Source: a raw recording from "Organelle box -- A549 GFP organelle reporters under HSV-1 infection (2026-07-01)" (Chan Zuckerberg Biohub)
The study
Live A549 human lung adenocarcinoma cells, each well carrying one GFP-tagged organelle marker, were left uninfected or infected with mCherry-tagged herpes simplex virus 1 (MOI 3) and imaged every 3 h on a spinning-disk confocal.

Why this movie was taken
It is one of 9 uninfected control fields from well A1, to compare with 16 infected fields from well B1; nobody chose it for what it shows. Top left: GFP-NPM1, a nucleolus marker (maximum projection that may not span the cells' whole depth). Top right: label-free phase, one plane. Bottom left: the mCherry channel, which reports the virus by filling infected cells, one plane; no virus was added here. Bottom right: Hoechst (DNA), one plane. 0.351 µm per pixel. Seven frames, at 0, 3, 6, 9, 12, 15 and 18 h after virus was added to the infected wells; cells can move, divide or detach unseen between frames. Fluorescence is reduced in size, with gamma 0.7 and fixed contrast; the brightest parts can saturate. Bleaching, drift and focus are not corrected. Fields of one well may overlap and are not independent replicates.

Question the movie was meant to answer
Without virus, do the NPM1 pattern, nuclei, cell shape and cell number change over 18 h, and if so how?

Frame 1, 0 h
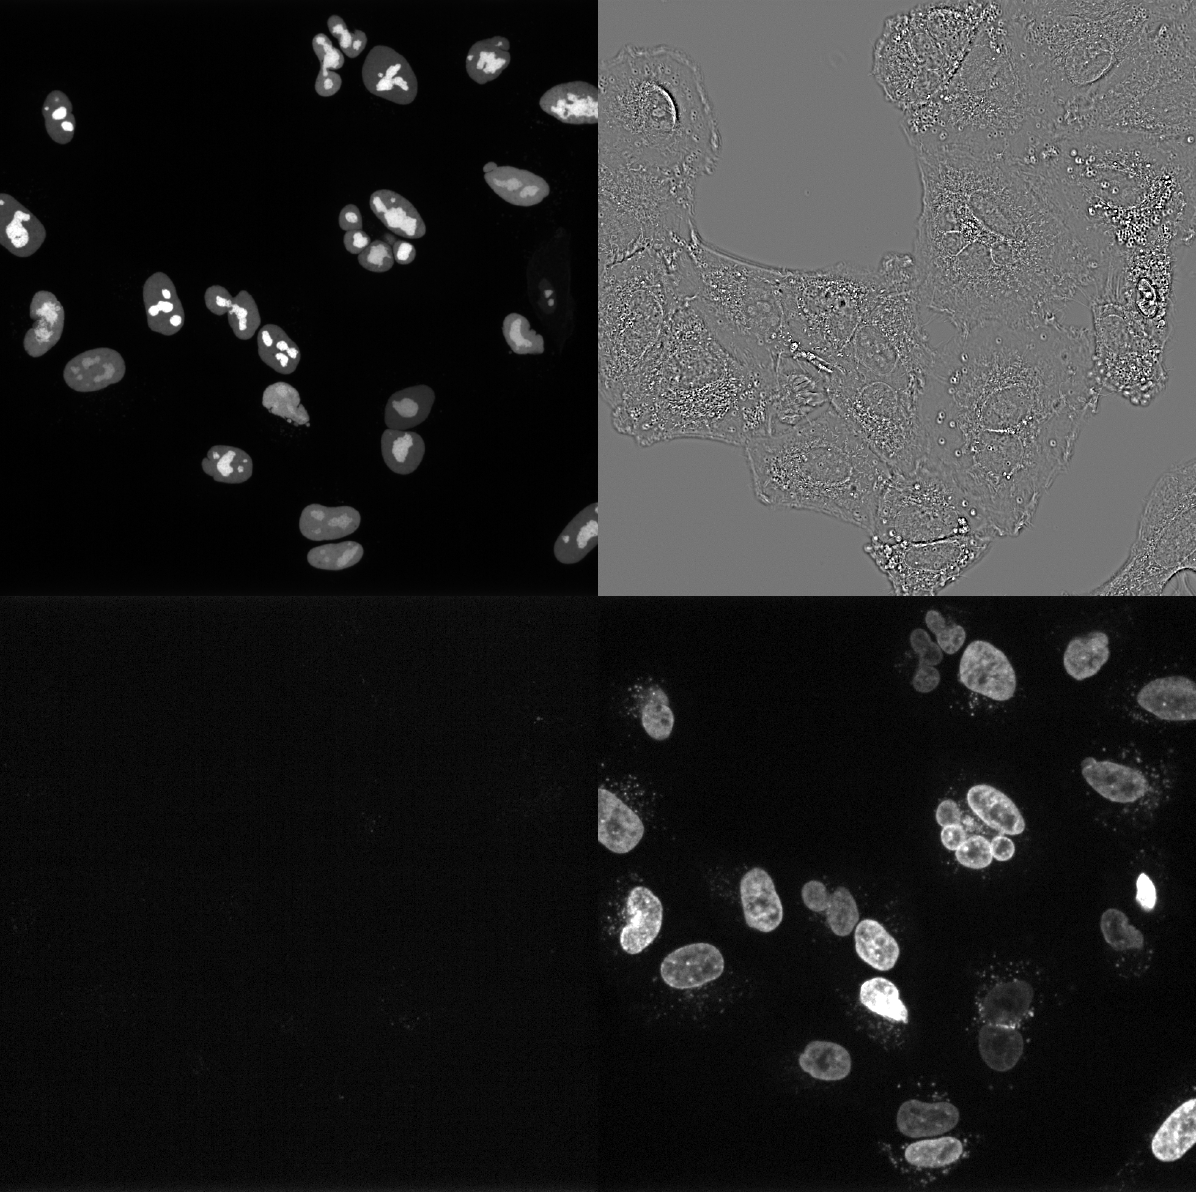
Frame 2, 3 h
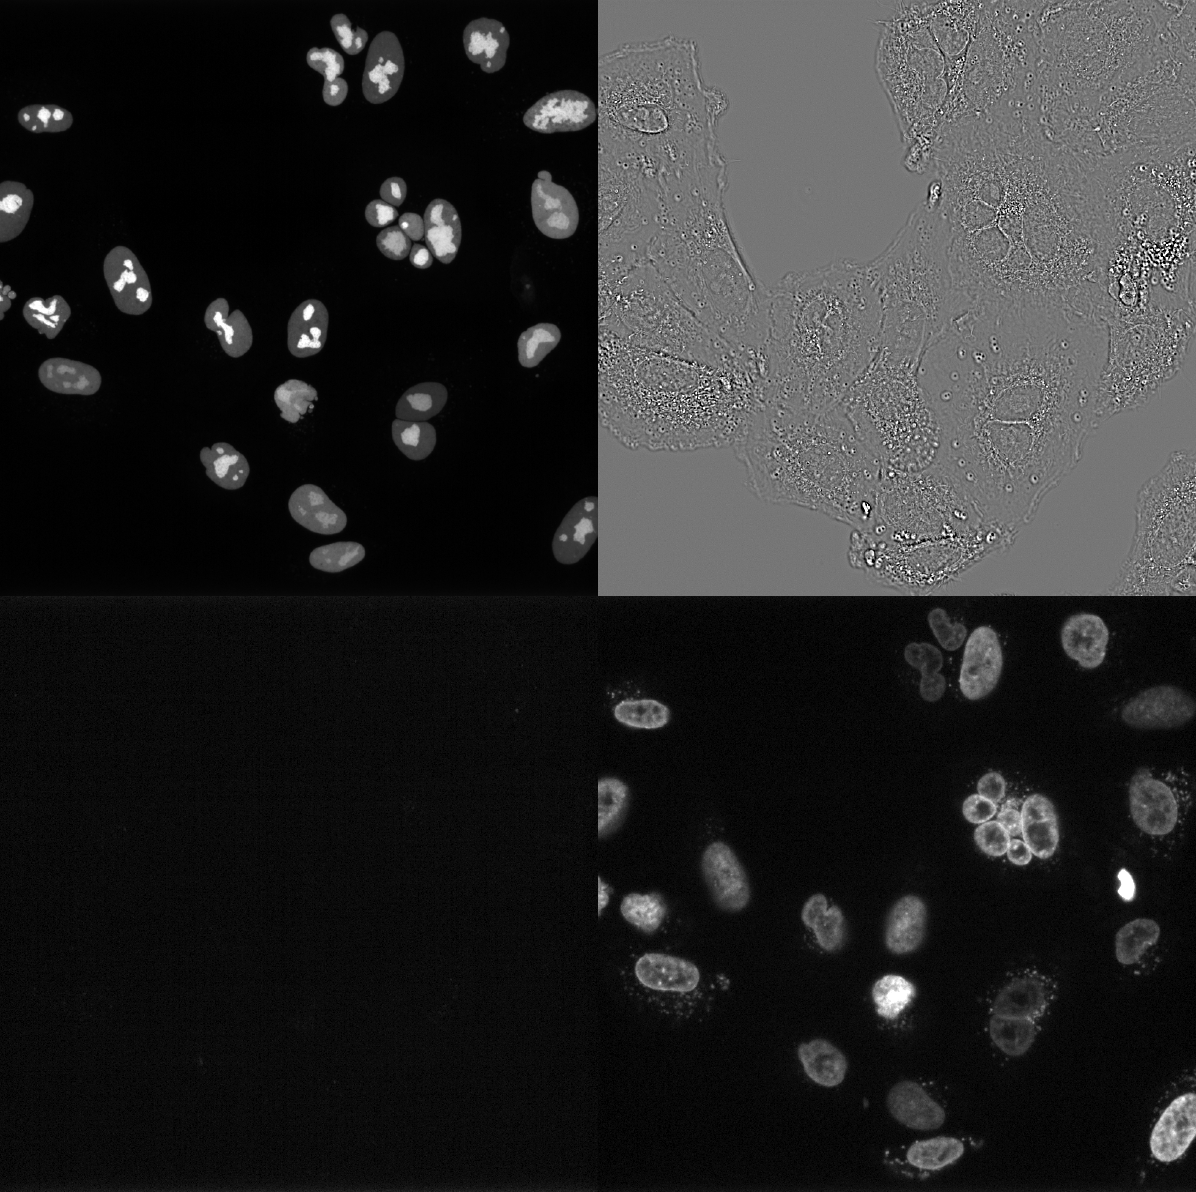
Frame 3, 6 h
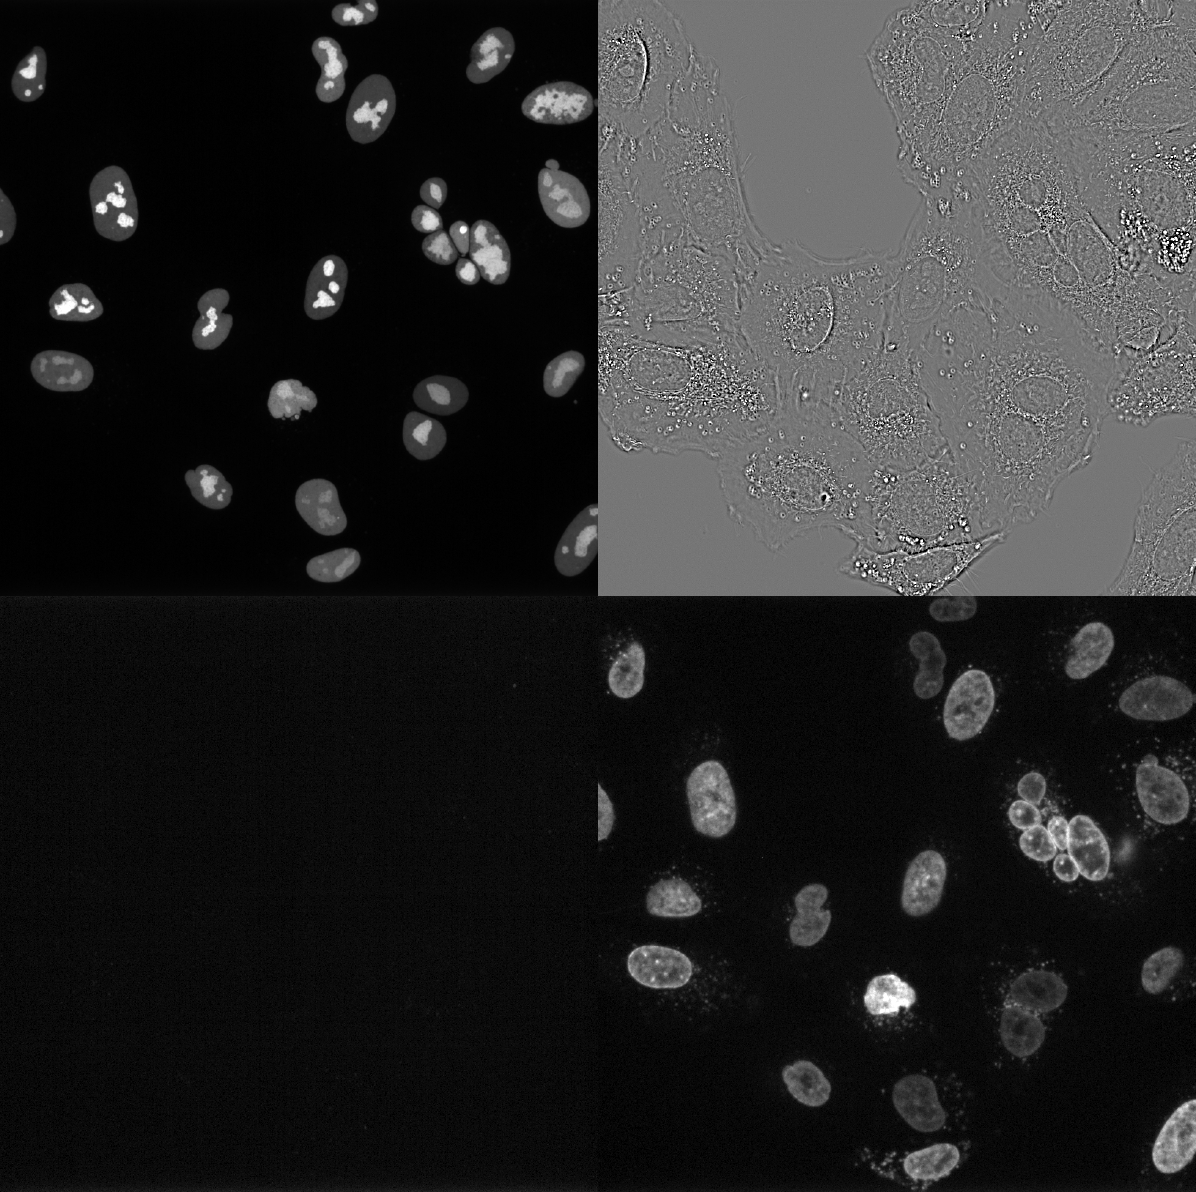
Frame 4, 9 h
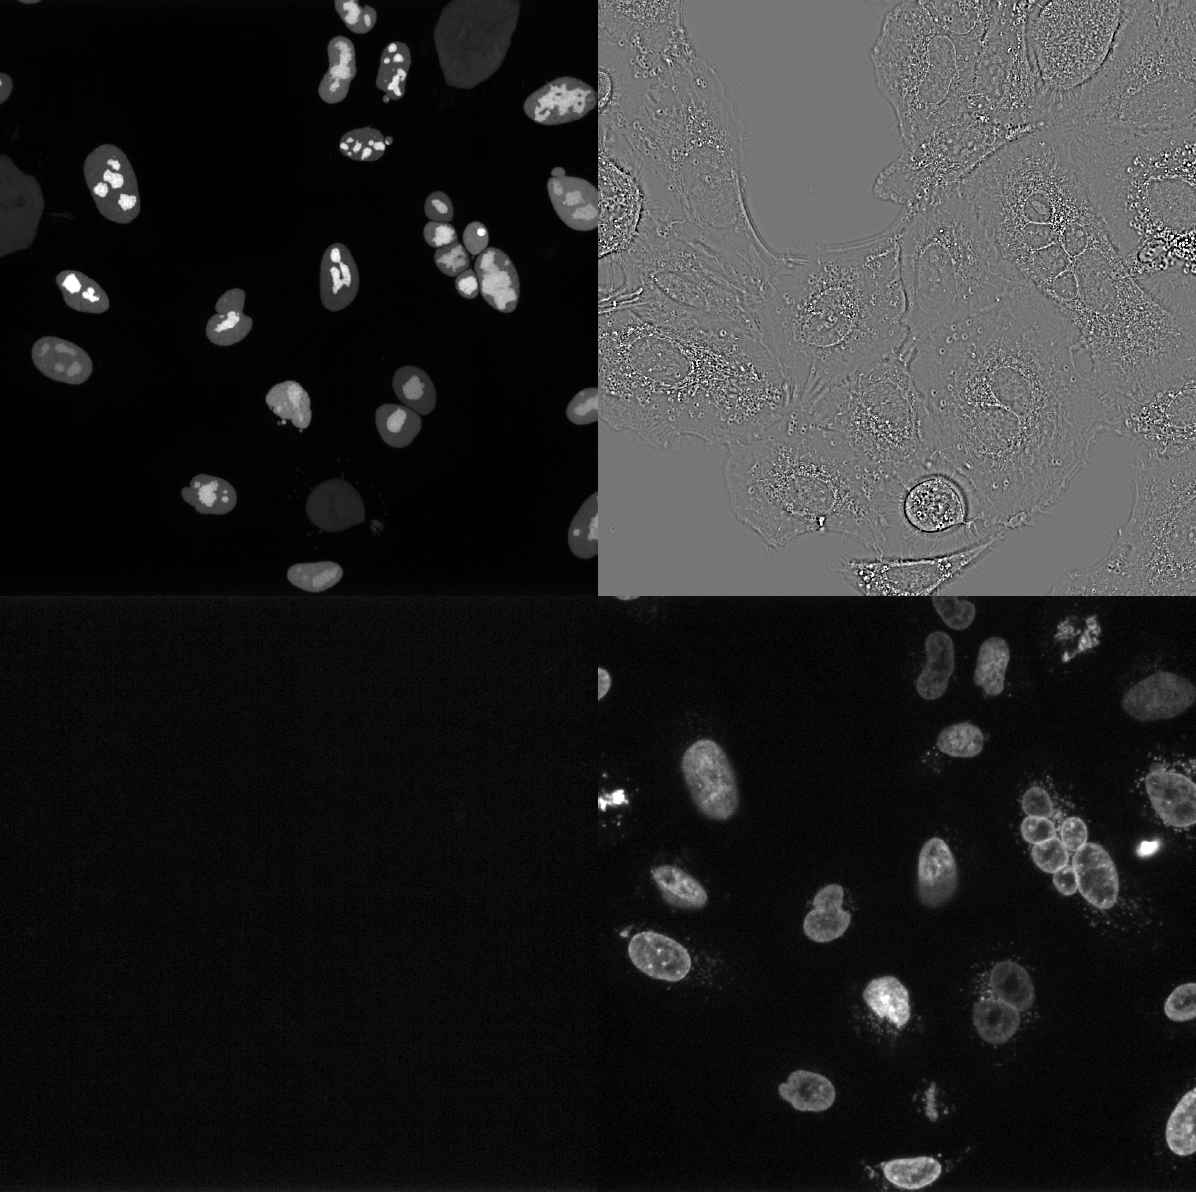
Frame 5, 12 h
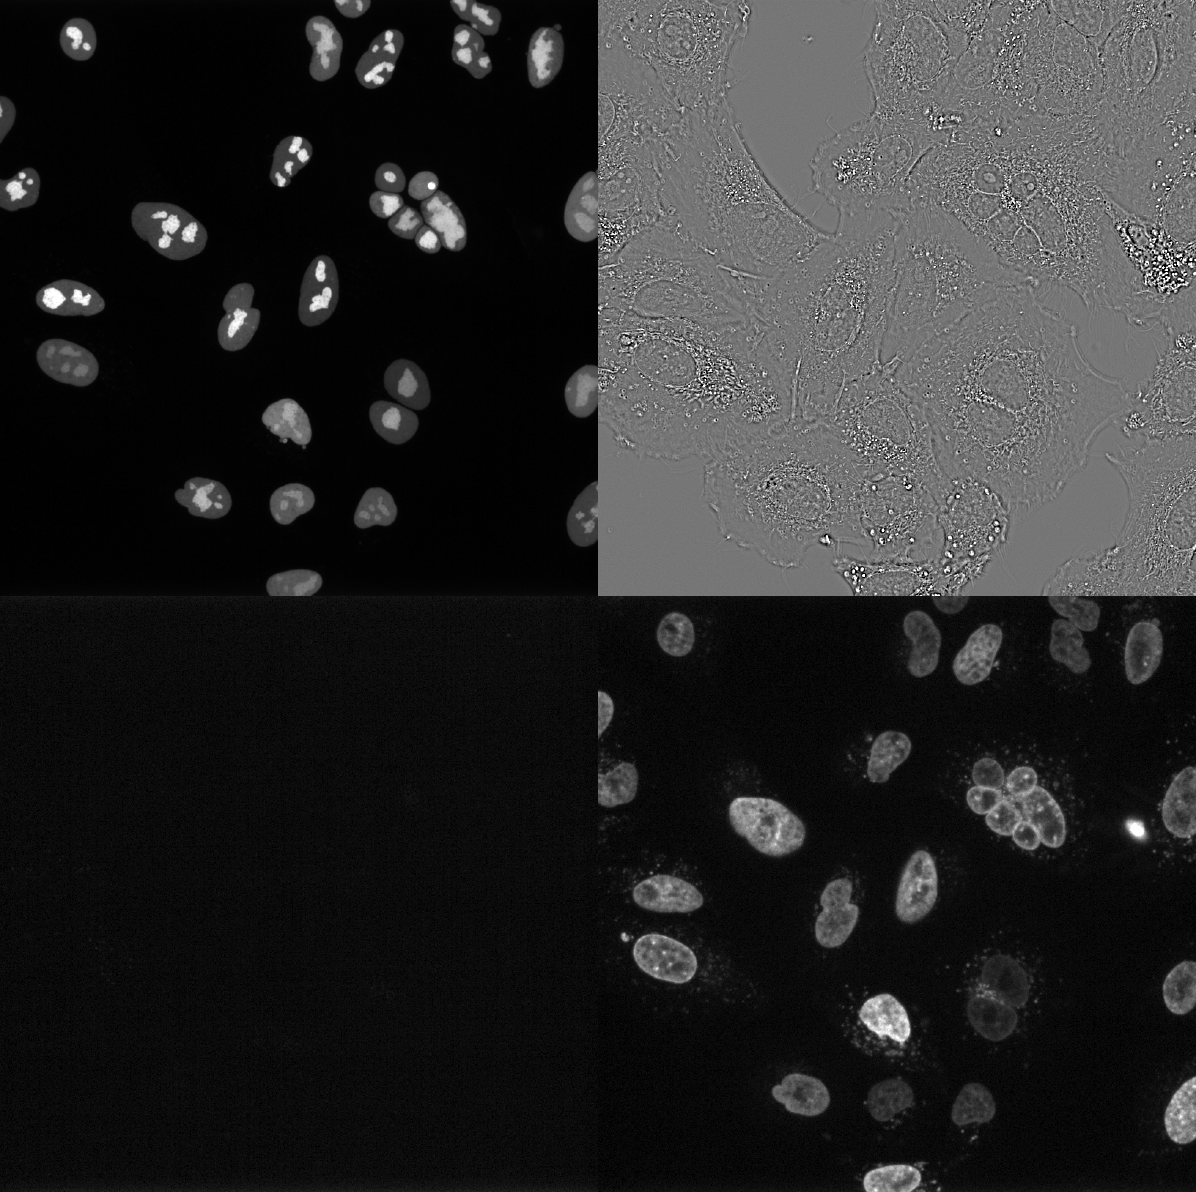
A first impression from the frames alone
One small nucleus of the six-nucleus cell holds a single compact NPM1 dot while its siblings hold large irregular bodies. Nuclei that appear to share one cytoplasm show very different NPM1 organisation. One small nucleus, seen first among the others at 3 h and at the cluster's edge from 9 h, keeps one small, round, very bright dot over an otherwise even nucleoplasm, while the others hold large, irregular or nucleus-filling NPM1. Common cytoplasm should equalise NPM1 supply, so the difference probably lies in each nucleus: rDNA content, rRNA synthesis or import. A round compact body is what a relaxed droplet without active rDNA might form, but that is a guess. Its later exposure also suggests it was pushed outward.

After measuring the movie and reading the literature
One nucleus among six has a tiny nucleolus
In an uninfected cancer cell that appears to hold six nuclei, one small nucleus kept a single round, bright nucleolar dot for at least 15 hours and more loose nucleolar protein than its five neighbours; the cause, perhaps few working ribosomal-RNA genes, was not tested.

The tests that would settle the cause, ribosomal-DNA labelling, EU and a membrane marker, cannot be run here, and the one proxy I could run came out mixed.

What is seen: in an uninfected A549 field, six nuclei lie pressed together in what phase suggests is one cell. One of the six holds a single round NPM1 dot, 2.3-3.0 µm wide, filling 6-10% of the nucleus; the others' nucleoli fill 13-54%. This holds in six of seven frames, 3 to 18 h. The dot matches a round body in phase at 12 h and, from 9 h, lower Hoechst. At 0 h the nucleus is only haze in both channels, most simply because it lay outside the imaged depth.

The first reader missed that this nucleus has the most free NPM1 of the six in 6 of 6 frames (0.244-0.309 against 0.139-0.215). Its dot is also the brightest body in 5 of 6 frames, though not at 3 h, and partly saturated. Among 219 size-matched detections elsewhere only 2 reach 0.88, whereas the dot measured 0.89-1.0; its roundness is not exceptional.

Several measurements restrain the story. The dot-to-nucleoplasm ratio, 2.8-4.1, lies inside the sibling range. GFP per Hoechst is lowest, or about level with the lowest sibling, so equal supply is not established. Siblings are graded: the top nucleus also has one compact body but little free NPM1, and the five siblings show no inverse relation between body size and free NPM1 (rho 0.15 to 0.70). Two small satellite nuclei in other uninfected fields lack a real nucleolus, yet their free NPM1 is not raised. No exact repeat appeared in five other movies.

The best explanation, at about 45%, is a micronucleus-like nucleus with few or no active ribosomal-gene arrays. Nucleoli form round such arrays; the nearest opened work, fly nuclei without rDNA, makes spheres of some nucleolar proteins but disperses another, so the dot may mark one small working array. Local polymerase I shutdown, which gives compact spheres under drug, and an ordinary small nucleolus in a nucleus with more GFP overall are about 20% each.

Projection could bias brightness and free NPM1 levels, because nuclear thickness is unknown; it is unlikely to create the dot. 'Pushed outward' is consistent with movement from 2-3 to 8-14 µm, no more. What is left as new is one live human nucleus beside five siblings. The record has no paper; older micronucleated-cell work, recalled but unread, probably covers the principle.

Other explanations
1. Local RNA polymerase I shutdown or DNA damage with rDNA present: about 20%. For: round compact body, raised nucleoplasm; CX-5461 gives compact spherical nucleoli. Against: untreated, steady 15 h, siblings normal. Test not possible: EU, UBF.
2. Ordinary small nucleolus in a nucleus with generally higher GFP concentration or thickness (small bodies look round): about 20%. For: body/nucleoplasm ratio is within the sibling range; D's Hoechst is the highest of six at 3-12 h; roundness is only at the round end of 219 other 4-10 µm² bodies (10th percentile 0.42, median 0.65); 11 other solitary bodies have ratio above 2.5. Against: dot intensity 0.89-1.0 exceeds their 99th percentile 0.83, only 2 of 219 reach 0.88; of 40 uninfected nucleus detections with nucleoplasm at or above 0.24, 1 also has a body at or above 0.9, and it is in the main movie at 9 h, probably D itself.
3. A separate cell over or under the group: about 8%. For: 0 h absence; Hoechst differs. Against: packed rosette round one granular centre in phase.
4. Projection or optics creating the dot: about 4%. Against: six frames, movement, phase and Hoechst agreement.
Other or mixed: about 3%.
0 h haze: outside the imaged depth is favoured (about 80%); rupture then refilling is not excluded (about 10%).

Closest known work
Nearest opened: PMC12717012 (passages), Drosophila embryos without rDNA. Same: loss of rDNA sends fibrillarin and Pitchoune into spherical 'neocondensates'. Differs: whole embryos; GC protein Modulo disperses; NPM1 not in the passages read. What is left as new: one live human nucleus with this NPM1 form beside five siblings, with untested cause.
PMC9385865 (passages): CX-5461 makes nucleoli compact and spherical; drug acts on all nuclei.
PMC10322708 (passages): micronuclei have defective transcription, linked to defective import, beside a normal nucleus; RNA polymerase II, nucleolus only a mask there.
PMC13726607 (passages): nucleoli form round NORs and need transcription; the micronucleus terms were not found in the returned passages.
PMC8015717 (passages): single-NOR territories; micronuclei only as a transfer tool.
PMC11670937 (passages): 0.19% multinucleated among untreated HeLa; no live NPM1 per nucleus in the passages read.
PMC10956046 (abstract only): purified NPM1 spheres; ZNF692 makes them irregular.
Memory only, not opened: marsupial PtK micronucleated cells in which NOR-less micronuclei hold small nucleolus-like bodies; if right, the principle is already known.

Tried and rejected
- Automatic segmentation merged touching nuclei (merged 'main' rows of 24 not used); hand-seeded runs 15, 34, 35 used for the cluster.
- Six-movie survey: 24 hits; only D at 9, 12, 15, 18 h had ratio above 3; it missed D at 3 and 6 h.
- Size-matched null: found D in 4 frames; 219 other detections.
- 'Less nucleolus gives more free NPM1' within the cluster: siblings rho +0.15 to +0.70, all six -0.35 to -0.03; rejected as a general rule.
- 'Changed partition' and 'equal supply', claimed in my first draft: not upheld by ratio and GFP/Hoechst.
- 'Brightest body in every frame': false at 3 h.
- mCherry bleed-through: local 10-11 against field 9.5-10.4.
- 0 h rupture: both GFP and Hoechst hazy, not supported, not excluded.

